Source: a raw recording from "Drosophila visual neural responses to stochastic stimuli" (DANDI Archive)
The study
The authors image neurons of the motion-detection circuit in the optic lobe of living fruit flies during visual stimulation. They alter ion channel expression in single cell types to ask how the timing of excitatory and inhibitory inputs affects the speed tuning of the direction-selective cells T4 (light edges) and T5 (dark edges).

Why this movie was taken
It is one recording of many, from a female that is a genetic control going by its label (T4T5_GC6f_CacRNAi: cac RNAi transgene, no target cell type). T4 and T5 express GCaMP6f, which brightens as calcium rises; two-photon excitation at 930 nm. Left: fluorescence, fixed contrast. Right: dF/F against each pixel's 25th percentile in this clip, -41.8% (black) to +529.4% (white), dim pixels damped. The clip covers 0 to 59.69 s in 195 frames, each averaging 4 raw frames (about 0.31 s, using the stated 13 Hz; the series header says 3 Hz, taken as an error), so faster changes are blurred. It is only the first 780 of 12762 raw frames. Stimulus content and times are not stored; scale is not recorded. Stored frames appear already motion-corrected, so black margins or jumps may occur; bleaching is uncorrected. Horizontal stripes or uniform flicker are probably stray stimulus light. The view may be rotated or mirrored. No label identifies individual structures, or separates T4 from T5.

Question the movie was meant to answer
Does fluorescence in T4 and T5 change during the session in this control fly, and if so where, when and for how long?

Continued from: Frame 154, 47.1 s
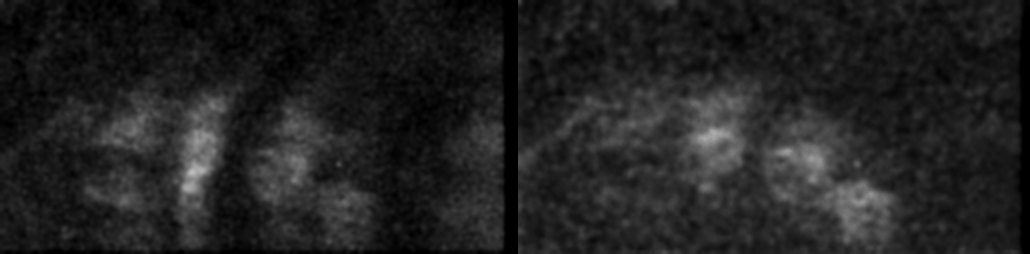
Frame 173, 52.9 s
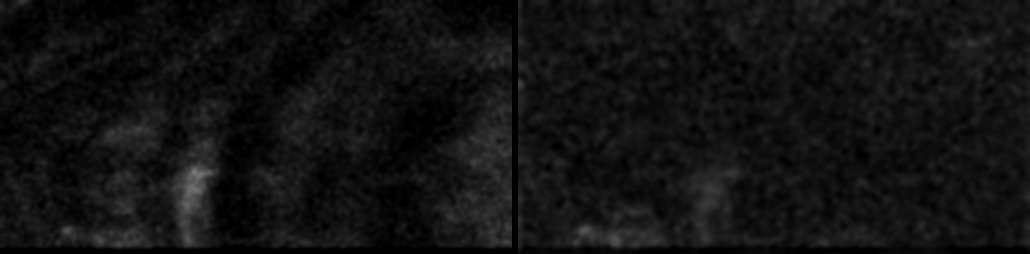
T4 and/or T5 neurites complete the fourth bout, as the active sites in both bands move away from the lower end until calcium entry probably stops. The inner band's front reaches its upper stretch at 47.7 s and fades at 48.0 s, when the far end of the opposite band holds a strong focus, several hundred percent in dF/F at its brightest. This extends the fronts seen at 47.1 s, consistent with an edge recruiting successive columns. By 48.9 s only a weak, elongated glow remains there; it lingers to about 50.5 s and is gone by 52.0 s. The thin outer process reappears at 47.7 to 48.0 s as the fronts reach the far end, and again near 51 s.

Outer-layer neurites in the lower patch then begin a weaker response at 48.9 s. It is strongest at 49.5 s and shifts to the lower end by 50 to 51 s, the same way as the first two bouts, as the lower inner band rises modestly. Both are weak by 52.9 s. The field-wide background falls over these seconds, as in the second bout, so a darkening stimulus could be driving this, but that is a guess.

The inner band looks shortened, its lower stretch bright while the rest dims, and margin glow lies beside the lower end, so tissue movement probably contributes to these late signals.

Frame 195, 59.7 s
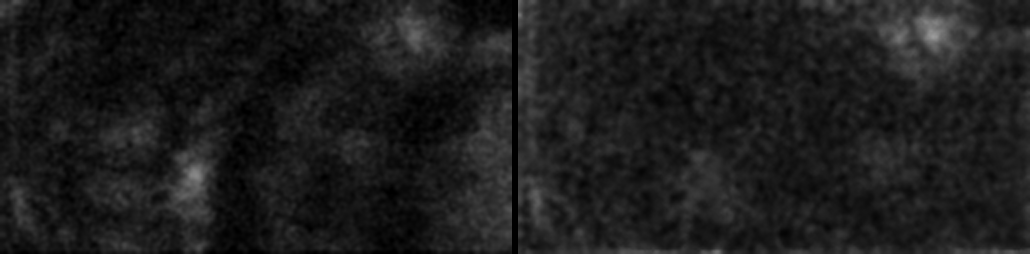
T4 and/or T5 neurites in the lower inner band fire in a fifth bout after about 5 s near rest. A weak rise there at 55.1 s stays small and is lost by 57.5 s, probably through the large shift the margins show then. From 57.8 s the same stretch shows bright clumps, which peak at 58.8 s at a few hundred percent dF/F, with a thin arc in the outer layer; by 59.7 s only a faint glow remains. Calcium entry has probably stopped, since the band keeps its resting glow. No advance up the band is resolved.

A patch beyond the opposite band's far end rises with the band, fades by 59.4 s, then brightens again at 59.7 s. This closely repeats the opening of the first bout about 49 s earlier, where the same two sites responded and the patch brightened again just before the first wave. The field-wide background also climbs again, probably stray stimulus light. A repeated stimulus explains all three best.

This control fly's calcium thus rises in five local bouts of a few seconds. The four waves within them are spaced about 11 to 12 s apart, and other control flies recorded the same way respond in nearly the same seconds, so the activity is very probably locked to the stimulus, although its content is not stored.

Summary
T4 and T5 neurons compare differently timed excitatory and inhibitory inputs from neighbouring points in space. From other work, motion in the preferred direction depolarises them and opens calcium channels, which GCaMP6f reports. Here they rested until 8 s, then showed five bouts. In the first (8 to 14 s), the inner band's lower stretch responded, then a wave crossed the outer layer from its far end to its lower end. The second (23 to 28 s) repeated that wave. In the third (32 to 36.6 s), slow outer-layer activity gave way to a strong inner-band front moving the opposite way. The fourth (46 to 53 s) repeated this reversed wave on both sides of the dark gap, followed by a weaker outer response. The fifth (57.5 s to the end) replayed the opening of the first about 49 s later. Edges crossing a retinotopic map, twice in each direction, explain this best, but stimulus records are missing.

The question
Yes: T4 and/or T5 fluorescence changes in this fly, repeatedly and locally. Most single sites stay bright for about 0.3 to 2 s, a few for 3 to 4 s; bouts last roughly 2 to 7 s, with near-rest periods of about 4 to 9 s. The waves cross the middle of the layers at about 12, 24, 35 and 47 s. Four other control flies are active in nearly the same seconds (correlation with this fly 0.62 to 0.86), so the changes are very probably stimulus-locked. Clear evidence comes from 11.1 to 13.2 s and 23.7 to 25.5 s (outer layer), 33.2 to 35.7 s (outer layer, then inner band) and 46.5 to 48.3 s (both sides of the gap). A field-wide background rise of about 20% or more, equal in the dark gap, is probably stray light, not calcium. Tissue movement makes margin signals and thin arcs uncertain. T4, T5 and layers cannot be identified, times depend on the assumed 13 Hz, and only about 6% of the recording is shown.

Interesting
1. Within each wave the active layers advance together, in one direction, at the same map position; what changes is which layer is strongest. The outer layer leads the two waves toward the lower end (about 370% against under 90% in the inner band in the first), and the inner band far exceeds the outer layer in the third, reversed wave. That is what layers sharing one map but preferring opposite directions should do; T4 and T5 axons are known to sort into four lobula plate layers by direction (PMC5582866). I am confident of the sequences, less that these are those layers. The weaker fronts could be non-preferred responses, passing axons or out-of-focus light. Recorded edges with layer markers would test it.

2. The background rises around the first and third waves and falls around the second and fourth. If this is screen light, light edges drove the former, perhaps through T4, and dark edges the latter, perhaps through T5. The opposite band responds most in the fourth. I am fairly sure of the background, unsure of the cell types. T4-only and T5-only drivers would test it.

3. A thin process appears at 3.7 and about 6 s, at 23.1 to 27.7 s, at 47.7 to 48.0 s and near 51 s. A similar fibre lights in another control fly at about 23.7 and 48 s, which favours its own calcium signal at those times; the early flickers could still be refocusing. A calcium-insensitive red marker and volumetric imaging would separate these.

